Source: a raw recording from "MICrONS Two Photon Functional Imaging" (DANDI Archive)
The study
Excitatory neurons in about a cubic millimetre of one male mouse's visual cortex (75-81 days old), where primary visual cortex meets three higher visual areas, were imaged over several days with a two-photon mesoscope. The same tissue was later reconstructed by electron microscopy, to relate visual responses to synaptic wiring.

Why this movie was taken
It is one of many scans sampling the volume, not chosen for any event. The mouse is awake, head-fixed on a treadmill, with the screen in its left visual field. Excitatory neurons express GCaMP6, brighter as calcium rises with firing. Single grey panel: one plane 350 µm deep, 1100 x 620 µm, 2.5 µm per pixel, field 6 of 8; area borders are not marked and the picture may be rotated or mirrored. 188 frames over 59.39 s, about 0.32 s apart, each averaging two raw frames; light smoothing, fixed contrast, no motion or bleaching correction. Screen: sports video to 3.8 s and 3.9-13.8 s; 3D scene 13.9-23.9 s; film excerpt 24.0-34.0 s; 3D scene 34.1-44.0 s; film excerpt 44.1-54.1 s; sports video from 54.2 s. Mean treadmill speed peaks at 1.1 cm/s (15-18 s); mean pupil radius ranges from 48 to 76 camera pixels.

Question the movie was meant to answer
Which neurons in this plane change brightness, when, and does this relate to the screen, treadmill or pupil?

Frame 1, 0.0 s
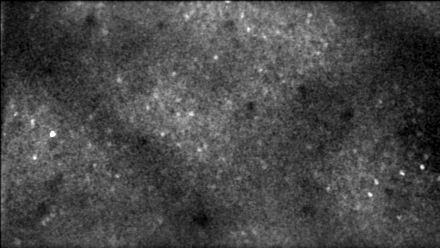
This plane cuts through excitatory neurons 350 µm down in mouse visual cortex, probably near the border of layers 3 and 4. Each cell sums input from the thalamus, local neighbours and other visual areas. When it fires, calcium enters through voltage-gated channels, and GCaMP6 binds it and brightens. The indicator rises quickly but decays over several hundred milliseconds or longer, so nearby spikes blur into one transient. In other recordings from awake mice, firing at this depth is sparse and selective, and arousal or running adjusts its gain. The changing clips, together with the treadmill and pupil records, test which of these influences drives each cell.

At the start, with a sports video playing, only a few cells stand out. The brightest is a compact body about 15 µm across, the size of a soma, with a few dimmer ones near it and another loose cluster on the opposite side of the plane. Most other somata barely rise above the neuropil, the mesh of labelled dendrites and axons that gives the diffuse glow. Small dark spots are probably vessels, which hold no indicator, and the broad dim bands probably lie beneath surface vessels that absorb light. One frame cannot separate firing from high resting calcium or strong expression; only later changes in brightness can.

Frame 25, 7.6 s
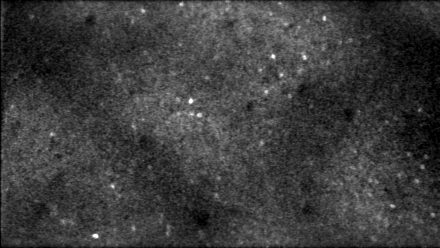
Different neurons are now carrying the activity, and the turnover settles part of the earlier question. The brightest cell at the start stays high to about 2.5 s, then declines in steps: roughly 60% of its signal above the surrounding tissue is gone by 6.4 s, it rebounds briefly at 7.0 s and is still visible at 7.6 s. Most of that signal was therefore probably calcium from firing rather than strong expression, with some spiking continuing. In the central group, some cells brighten at 1.3-2.5 s and fade. Neighbours within tens of micrometres light up around 3.2-4.8 s, and one of them remains bright to 7.6 s. A cell near the plane's edge and several in another patch do likewise. Signals this long outlast a single spike's transient, suggesting repeated firing.

The switch to a second sports clip has a plane-wide correlate: neuropil, the summed activity of dendrites and axons, rises in every patch to a peak at 4.1-4.8 s and falls below its earlier level by 6 s. With the mouse still and the pupil slightly shrinking, this fits a visual onset response. One central cell joins before the switch, however, and one switch cannot prove the link. Vessels and somata hold their positions, arguing against tissue movement.

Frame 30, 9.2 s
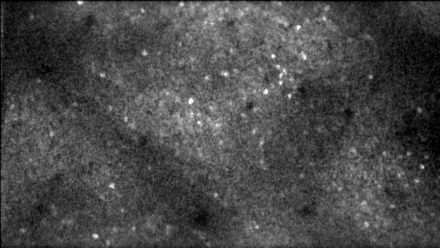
A local group of neurons is joining the activity while the same sports clip continues, so a change of clip cannot explain this recruitment. In the group beside the vessel shadow, one cell brightens by 8.3 s. Several others within about 100 µm follow at 8.6-8.9 s, and most remain bright at 9.2 s. Neighbouring cortical cells view overlapping parts of visual space, so an object or movement crossing their shared receptive fields could recruit them together. Common local input or a change in internal state is also possible.

The responses remain cell-specific. The brightest central neuron stays high while the two just below it fade, and a bright cell near the far edge dims by 9.2 s. The neuropil recovers from its earlier dimming, especially around the active central tissue, probably as more dendrites and axons carry calcium signals. The mixed rises and falls argue against a uniform gain change, and the tissue stays at the same depth to within about a micrometre, so movement does not explain them.

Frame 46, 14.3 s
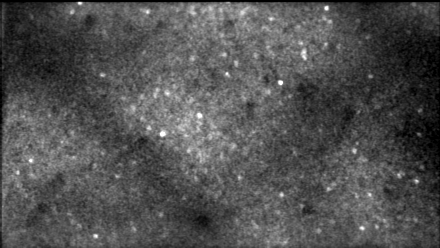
The local network passes through a burst of recruitment, then narrows to a few persistent cells, all within the same sports clip. Between 9.5 and 10.8 s several central neurons light up, including three or four around and below the small vessel. Shared input, perhaps from a brief image feature, could explain the close onsets, but the fading is staggered: some are dim by 12-12.7 s, with the brightest central cell of the last note, while others hold to about 13.7 s. Another central neuron beside the vessel shadow switches on abruptly at 11.1 s and stays bright.

In the group beside the vessel shadow, most cells have dimmed by 10.2 s, yet one dips slightly and then strengthens to stay bright from 11.8 s. Neighbours recruited together therefore need not stay coupled; tuning and local inhibition may separate them.

At about 14.0 s, within a frame of the switch to the 3D scene, a central neuron that had fired around 4.5-8 s brightens again, some 20 µm from another earlier active cell. That timing fits a visual onset response in this neuron. The neuropil rise is different: it begins across several patches near 13.0-13.3 s, before the switch, as the pupil dilates and slow treadmill movement is recorded. Arousal or late features of the sports clip therefore probably started it.

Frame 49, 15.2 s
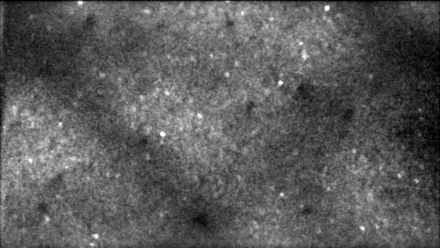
Summed drive keeps rising throughout the plane after the switch to the 3D scene, most strongly across the vessel shadow, while single neurons go their own way. Neuropil brightens in every patch from 14.3 to 15.2 s, the central tissue included, as the pupil widens and the treadmill begins to move. A signal this widespread suggests shared input: in other recordings from mouse visual cortex, neuropil activity is coherent over at least 200 µm, much more than cell firing [PMC5519560]. Arousal, the new scene, or both could supply it.

The central neuron recruited near the switch is bright to 14.6 s, then loses about a quarter of its signal by 14.9 s and is still faintly visible at 15.2 s. This fits a short burst of firing followed by indicator decay. Its neighbour beside the shadow stays bright, so the fall is not shared by all cells.

Across the shadow, one cell beside a small vessel appears at 14.9 s, and another about 230 µm away strengthens by 15.2 s, while a previously bright cell there fades. Image features may now be reaching neurons that view another part of visual space, or a local circuit may be responding later. Vessels and static tissue keep their positions and depth, so these are changes in cells.

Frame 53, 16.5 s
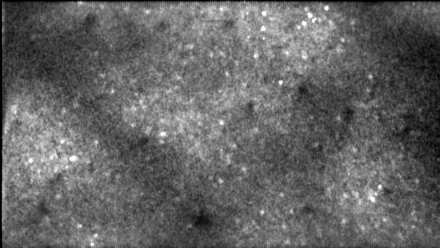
Neurons are being recruited in several separate patches as the walking bout gathers, about 2 s into the same 3D scene and too late for a simple response to its onset. The strongest burst is near the long edge of the plane, around a cell that was already bright. Two neurons about 110 µm apart brighten by 15.9 s, and by 16.5 s several close neighbours join. This stepwise onset suggests shared visual or local recurrent input.

Neuropil climbs at the same time in every patch, most in the long-edge cluster and across the vessel shadow, while the pupil widens. This fits arousal adding drive or gain throughout the plane. In other recordings made during visual stimulation, about half of excitatory neurons in this cortex responded to locomotion [PMC5030095], so a partial, patchy recruitment of cells is expected.

Across the vessel shadow, one cell climbs from 15.6 s and stays bright, while the cell there that had strengthened by 15.2 s fades. Two cells in a distant patch rise by 15.9-16.2 s, and a new central one appears at 16.2 s. The persistent cell beside the shadow dims, so walking is not simply exciting every cell. Vessels and static tissue hold their position and depth even during the movement.

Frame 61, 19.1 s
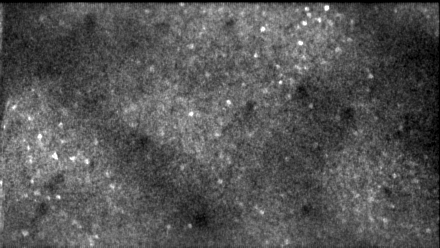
The network passes through a wide but brief rise in activity while the mouse walks, then settles onto fewer sources of signal. Neuropil in every patch reaches its highest level so far at about 17.2 s, and more neurons are bright at 17.5 s than at any earlier moment. It dims over the plane by 18.7-19.1 s, least across the vessel shadow, as the walking interval ends. The pupil does not narrow over this fall, so the drop follows walking, or the changing 3D scene, better than pupil-linked arousal.

Individual neurons still differ. Two central cells about 100 µm apart appear by 17.5 s and decline slowly but remain visible at 19.1 s, while two earlier bright central cells fade. Across the shadow, several cells join from 17.5 s and stay bright against the falling neuropil, so dimmer excitation or optics cannot explain everything. The long-edge cluster keeps its brightest cell, gains one neighbour and loses another, whereas the distant patch goes quiet.

Static tissue structure shows no depth change beyond about a micrometre, so these gains and losses are mostly changes in firing.

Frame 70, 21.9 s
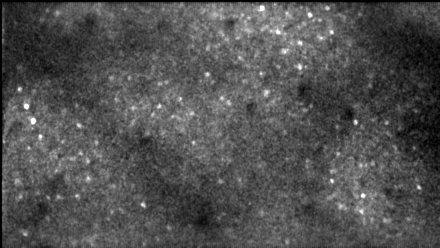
The network recruits a new set of neurons after the walking bout has ended, still within the same 3D scene, so neither walking onset nor a clip switch can time this handover. Between 20.0 and 21.6 s dozens of neurons switch on, in nearly every patch, although summed neuropil hardly changes. Firing is therefore redistributed among cells rather than raised overall. The pupil stays wide through this period, so arousal may permit the recruitment but does not explain which cells join.

Across the vessel shadow, one cell peaks at 19.7-20.0 s, a second about 40 µm away rises by 20.0-20.3 s, a third about 40 µm further on by 20.6-21.0 s, and a fourth beyond it at nearly the same time. The neighbouring cluster from the walking bout fades. This ordered onset could reflect an image feature crossing adjacent receptive fields, but so few cells cannot distinguish that from local recurrent input or differences in tuning.

The distant patch, quiet at 19.1 s, reactivates: several cells brighten from about 20.3 s and its neuropil peaks near 21.6 s, as neuropil across the shadow dims. Opposite trends argue against one global arousal effect. The long-edge cluster's brightest cell weakens while others join, so its local drive continues through different neurons.

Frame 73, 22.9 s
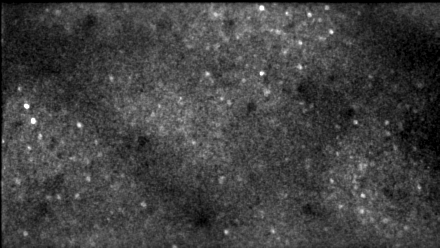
The summed drive to every patch is falling within the unchanged 3D scene, while a few neurons keep firing or join against the trend. From 21.9 to 22.9 s the neuropil dims around the long-edge cluster, the distant patch, the tissue across the shadow and the central tissue. Several somata fade with it, although the brightest long-edge cell persists. Weaker visual input or rising local inhibition could cause this. Falling arousal is less likely, because the pupil stays wide, and the tissue keeps its depth.

One central neuron, faint at 21.9 s, brightens sharply by 22.2 s and stays bright, while its neighbours change little or fade. This suggests a selective burst of firing, with indicator decay helping prolong it. Two more cells emerge near the opposite long edge by 22.5-22.9 s.

Across the vessel shadow, the second and third cells of the earlier sequence stay bright together, and a fourth roughly in line fades. That weakens the idea of one feature sweeping past, and favours sustained drive to these two cells.

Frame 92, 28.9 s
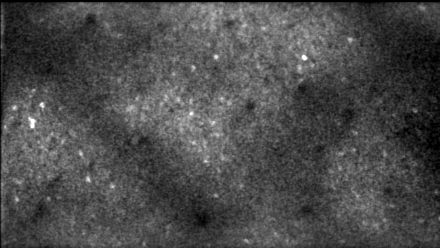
The population nearly falls silent across the switch to the film excerpt (24.0 s), then rebuilds over seconds rather than at its onset. Neuropil is still sinking when the film starts and reaches its lowest point so far near 24.1 s; the pupil stays wide, so loss of arousal does not explain the trough. One last neuron had fired at 23.2-23.5 s, against that decline, before fading. The selective central neuron and the brightest long-edge cell fade slowly, at about half their peak or less by 26.0 s and faint by 27-28 s. Calcium clearing after firing slows would produce this. Most active somata in the distant patch also fade by then.

By 27.0 s, three central neurons within about 80 µm brighten together as neuropil recovers across the plane, too late for an onset response. Two clearly dim by 28.9 s, while a cell about 300 µm away, visible by 27.9 s, becomes the brightest there. A film feature or shared local input could drive this relay.

Across the vessel shadow, one of the persistent pair weakens while the other gains a bright, touching neighbour, probably a second neuron. The distant neuropil is fairly bright by 28.9 s, yet few somata stand out, so incoming axons may be active without strong local firing. The static tissue keeps its depth, so the cells themselves have changed.

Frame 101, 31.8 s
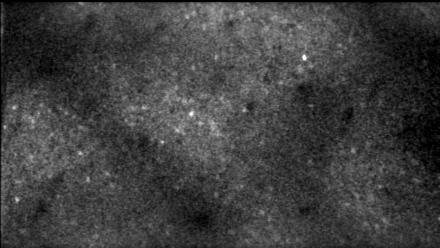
One central neuron fires again within the same film excerpt, while most of the plane quietens. Bright at 28.9-29.2 s, it sinks almost into the neuropil by 30.5-30.8 s, then brightens sharply by 31.1 s in the same place and stays bright. The fast return fits a second burst of spikes, perhaps because its preferred feature re-entered its receptive field. A neighbour about 150 µm away fades over the same seconds and the tissue keeps its depth, so this is selective firing rather than movement.

Beside the vessel shadow, another cell emerges by 31.1 s and strengthens by 31.8 s. The cell about 300 µm away stays bright throughout, probably through continued firing.

Across the shadow, the touching pair fades steeply, most of the loss falling between 30.5 and 31.8 s, while a cell in the same tissue brightens by 29.9 s and persists. Neuropil dims here and in the distant patch, suggesting weaker summed input. The pupil is at its widest in these seconds, so the quietening is not explained by lower arousal.

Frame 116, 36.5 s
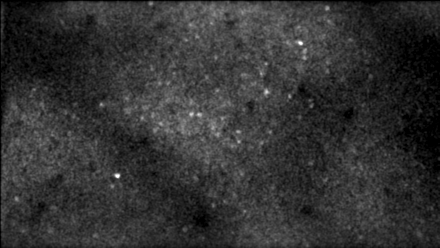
The network wakes from a quiet state around the switch to the 3D scene (34.1 s), and different cells then keep activity going. The number of bright neurons roughly doubles from 33.0 to 34.3 s, though fewer join than at the first sports switch. The central neuron that had fired again gains a bright neighbour about 20 µm away. This is the same soma that brightened near the 13.9 s switch to a 3D scene, so it may favour something common to those moments. Near the vessel shadow, a second cell appears abruptly at 34.3 s close to the old bright one and outlasts it. Several cells form a loose row beside a small vessel by 34.9 s, though one was already faintly active at 32.4 s.

Across the vessel shadow, one neuron is bright at 34.3 s; another, about 27 µm away, appears by 34.6 s and stays the brightest to 36.5 s as the first fades, suggesting later drive or sustained firing.

Neuropil starts to brighten at 33.7 s, before the switch, peaks at 34.3 s and then dims. The new scene may have added to this rise but did not begin it; the end of the film, or internal drive, probably did. The pupil narrows slightly, giving no sign of an arousal surge.

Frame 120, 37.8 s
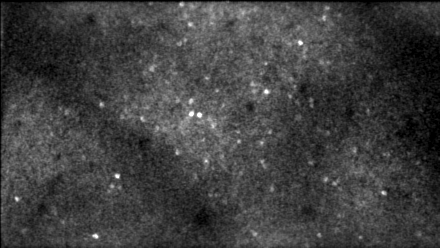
Many neurons fire anew about 3 s after the switch to the 3D scene, out of the quietest moment so far (36.5-36.8 s), so something later in the clip or local circuit drive must start this wave. The central pair, about 20 µm apart and dim at 36.5-36.8 s, brightens together by 37.2 s and stays high to 37.8 s. Onsets within about one frame suggest shared input, though this sampling cannot show spike synchrony. A third cell about 33 µm from the pair joins by 37.5 s, while another neighbour peaks then and fades.

Across the vessel shadow, the brightest cell weakens slightly by 37.8 s, but two close neighbours emerge and a cell near the long edge appears abruptly at 37.5 s. The distant patch follows at 37.8 s, with several somata and brighter neuropil.

Such widespread recruitment fits scene motion reaching many receptive fields. Arousal is a poor candidate, because the pupil is narrowing and the mouse is still. The tissue keeps its depth, so the new cells are newly active.

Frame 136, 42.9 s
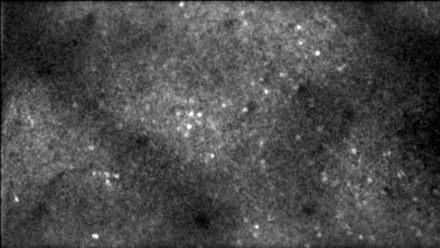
The network fires in two waves separated by a lull, all within the same 3D scene and before its end at 44.0 s, so neither wave is timed by a clip switch. At 38.7 s several neurons near the small central vessel brighten; most fade by 40.3 s, but two last longer. The central pair stays high to 40.3 s, dims by 41.3-41.9 s and partly recovers by 42.9 s. This similar course supports shared drive, although similar indicator decay would also keep them in step.

As neuropil rises from 41.9 s, different cells join: one about 30 µm from the pair brightens strongly by 42.9 s, and another appears in the cluster near the long edge. Across the vessel shadow, the dominant cell weakens while a tight row of sources spanning about 60 µm brightens beside it. Because they rise as that cell falls, they are probably separate neurons rather than one dendrite of it. The distant patch's bright cell is lost, while its neuropil and other somata strengthen.

New scene motion or shared cortical input could drive the second wave. Arousal probably does not, because the pupil keeps narrowing and the mouse is still. Static tissue shows no depth change, so the row reflects new activity.

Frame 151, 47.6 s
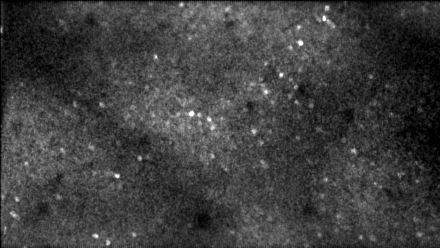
Many neurons hand over their firing around the switch to the film excerpt (44.1 s), but the broad rise in drive starts first. Neuropil is already brighter by 43.8 s across the central tissue, the vessel shadow and the distant patch. It peaks around 43.8-44.5 s, then dims to 47.6 s. Late scene motion or shared cortical input probably began it; the pupil is at its smallest and the treadmill was still at the onset, so arousal is unlikely.

The central pair brightens together by 43.8 s, but from 45.1 s one stays high while the other weakens, weakening the earlier case for tightly shared drive. Their neighbour fades after 42.9 s. A cell about 65 µm from the brighter one strengthens at 44.5 s and peaks by 45.1-46.1 s, and another beside it follows at 46.7-47.0 s.

In the long-edge cluster, one cell fades as two others strengthen, consistent with different tuning to the film. One of the two switches on at 44.5 s together with a thin process reaching about 35 µm from it, probably one of its dendrites carrying calcium into view. Across the shadow, the row dwindles to a single end cell, and since the tissue keeps its depth, its other members have probably stopped firing.

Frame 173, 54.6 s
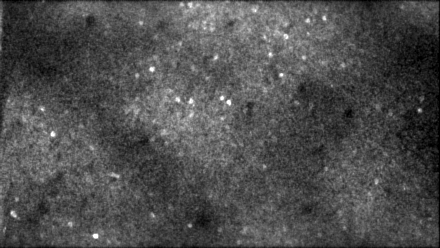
The network keeps a few neurons firing through the film excerpt, then recruits new ones around the switch to sports video (54.2 s). The brightest central cell holds to 51.1 s, then fades by 52.4 s as two others about 33 µm apart brighten. These dim by 53.4 s, one only partly, and brighten again by 54.6 s, suggesting two bursts with some shared input.

About 100 µm from the old cell, a different pair about 20 µm apart fires before the switch: one member at 53.4 s and its partner at 53.7 s, both strong by 54.0 s. Onsets a frame apart suggest common drive from the film or the local circuit, not from the new clip.

The switch itself brings new cells in the long-edge cluster and across the vessel shadow, with brighter neuropil in every patch by 54.6 s. Because the neuropil was flat beforehand and the pupil is steady, this fits a visual onset response within 0.5 s. One recruit is the soma that was brightest at the start of the movie, also during sports video, so it may prefer features of that footage.

Across the shadow, a cell near the opposite long edge, bright since 37.5 s, stays intense throughout, so its drive spans the switch.

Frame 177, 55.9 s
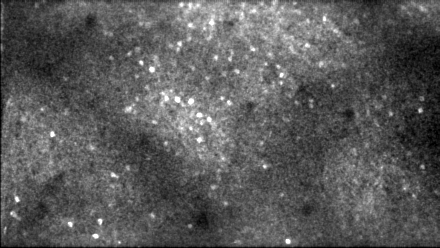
The network widens its response over 0.7-1.7 s after the switch to sports video, recruiting neurons in sequence rather than in one onset volley. About twice as many cells are bright at 55.9 s as at 54.6 s, nearly matching the walking peak although the treadmill is almost still, so strong recruitment does not need walking. In the central tissue, three close neighbours emerge from 54.9 s and are bright by 55.3 s. By 55.6 s, a cell about 60 µm beyond them and others in the opposite direction have joined. Meanwhile the 20 µm pair, which fired before the switch, dims steadily to 55.9 s, consistent with indicator decay after an earlier burst. The cells 33 µm apart differ in timing: one climbs on at 54.9 s, while the other dips and recovers by 55.3-55.6 s, weakening the case for tightly shared input.

Across the vessel shadow, several cells brighten by 54.9-55.6 s around the already intense one, and a distant long-edge cell appears abruptly at 55.6 s. Neuropil also rises in the central tissue and distant patch. Later image features and recurrent excitation could both contribute; the pupil barely changes, so a rise in arousal is less likely. Static tissue keeps its depth, so these cells are newly active.

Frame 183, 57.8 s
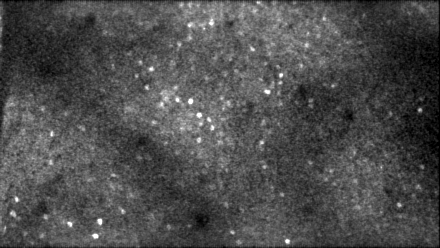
The network is narrowing again about 2-3.6 s into the sports video, though a few neurons still join, so continuing image features or local input probably time these late onsets. One central cell, faint at 55.9 s, is strong by 56.5 s and stays bright to 57.8 s, while two neighbours about 40-55 µm away change little. Another appears at 56.5 s, about 20 µm from a cell of the earlier sequence. Both then dim by 57.8 s, consistent with a short burst and indicator decay, while two older cells nearby hold most of their signal.

Summed drive is falling: neuropil dims across much of the central tissue and the distant patch by 57.5-57.8 s. Yet one distant neuron brightens at 56.8 s and persists. Across the vessel shadow, one cell emerges by 56.5 s and later weakens, another appears at 57.5 s, and three intense cells persist. Weaker visual input or adaptation could explain the dimming; the pupil does not narrow, so lower arousal is unlikely, and static tissue shows no depth change.

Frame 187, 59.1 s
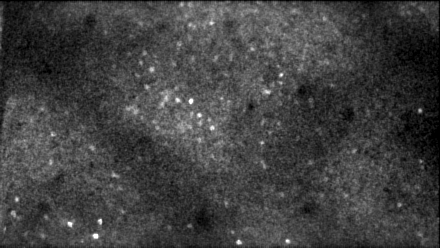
The network keeps narrowing 3.6-4.9 s into the sports video, so the activity recruited after the switch is giving way to a few sustained neurons. In the central tissue, two cells in the row dim gradually and are nearly lost in the neuropil by 59.1 s, consistent with indicator decay after firing slows. The brightest cell holds its signal, so its drive probably continues. Long-edge cluster cells fade too, and neuropil dims over the central tissue and distant patch, fitting weaker summed input or adaptation. The pupil stays slightly wider than before, so falling arousal is unlikely.

Selective recruitment persists: near the opposite long edge, one neuron jumps at 58.4 s and stays bright, while a steady neighbour about 120 µm away weakens slightly. Beside the vessel shadow, a small patch brightens by 58.8 s. Across it, the three intense cells remain.

The tissue holds its position and depth, so these fades are real declines in signal. Over the minute, screen switches and walking sometimes accompanied recruitment, but neither timed most cells' activity, and one pass cannot establish tuning.

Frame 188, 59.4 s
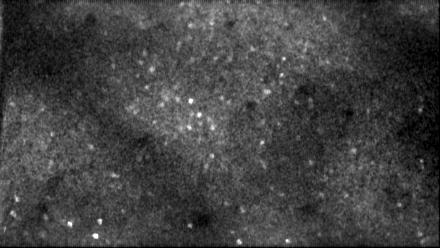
A few neurons appear to start firing in the last 0.3 s, even as the rest of the response keeps shrinking. In the central tissue, one neuron about 40 µm from a steadily bright cell stands out abruptly, and another appears roughly 70 µm beyond the group. These two, about 90 µm apart, also switched on together at 41.6 s in the 3D scene, so a repeated joint onset suggests that they share an input. A third emerges about 40 µm from an active cell in another part of the plane. GCaMP6 can rise this fast during a burst of spikes, so selective drive late in the sports video could explain them.

One central cell and one near the short edge lose about a third of their signal within a single frame. Changes of this size occur often in single frames of this movie, so they do not show that the cells stopped abruptly. Static tissue keeps its depth, making movement a poor explanation. The brightest central cell and the three intense cells across the shadow persist, so their activity probably continues. With no later frame, neither the new onsets nor the losses can be confirmed.

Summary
Excitatory neurons at this depth combine thalamic, local and feedback input. Their spikes admit calcium, which GCaMP6 reports with a decay that blurs nearby spikes together. Throughout the minute, a minority of neurons were bright at once, and membership kept changing. The first bright cells faded over several seconds, and others took over within the same sports clip. As the mouse began to walk (15-18 s), neuropil rose in every patch to the minute's peak at 17.2 s and the long-edge cluster fired strongly. A second wave recruited dozens of other neurons at 20.0-21.6 s, after walking; activity then collapsed to a trough at 24.1 s, just as the film began. It stayed low, apart from small groups, until 36.8 s. Recruitment spread again at 37.2-38.1 s and from 41.9 s. The sports switch at 54.2 s brought staggered recruitment that rivalled the walking peak, then narrowing by 59.1 s. Neuropil rose and fell almost together in all patches, whereas somata did not. This fits selective neurons riding on a broadly shared drive. Static tissue showed no lateral or depth shift beyond about a micrometre.

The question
Partly. Which neurons changed, and when, is clear: compare the long-edge cluster at 16.5 and 31.8 s, or the central neuron bright at 31.8 and 47.6 s but not at 16.5 s. The link to the screen is suggestive: neuropil rose just after the switches at 3.9 and 54.2 s, but began before those at 13.9, 34.1 and 44.1 s and was at a trough at 24.0 s. Most turnover fell within clips. The set of active cells was more alike in neighbouring clips (34-54 s, r = 0.72) than between the two 3D scenes (r = 0.16). Walking accompanied one broad rise, but a single slow bout cannot separate it from the scene. The pupil, known only as 3 s means, did not follow overall brightness (r = -0.08): it was widest while activity was low (27-36 s) and smallest near the 44 s peak. Screen brightness also affects the pupil, so arousal is not fully excluded. Tuning would need repeated clips and finer behaviour traces.

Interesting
1. Two central neurons about 20 µm apart brightened together at 37.2 s, but only one was strong at 47.6 s and the other at 59.4 s. They may share some input yet differ in tuning. Confidence is moderate to good, because the tissue did not move. Test with repeated clips, and compare their inputs in the electron microscopy.

2. The soma brightest at the start, and one in the distant patch, were both strong during the opening sports video and rose again at 54.6-54.9 s, just after the return to sports video; both averaged far less in the 3D and film clips. They may prefer features of such footage. Confidence is low to moderate, because there was one return. Test by repeating the clips in shuffled order.

3. One neuron across the vessel shadow stayed bright from 37.5 s to the end, through a 3D scene, a film and sports video. It may fire persistently, or respond to features common to all three. Continued brightness is secure, its cause is not: calcium handling could prolong it. Record its spikes electrically alongside GCaMP6, with and without visual stimulation.

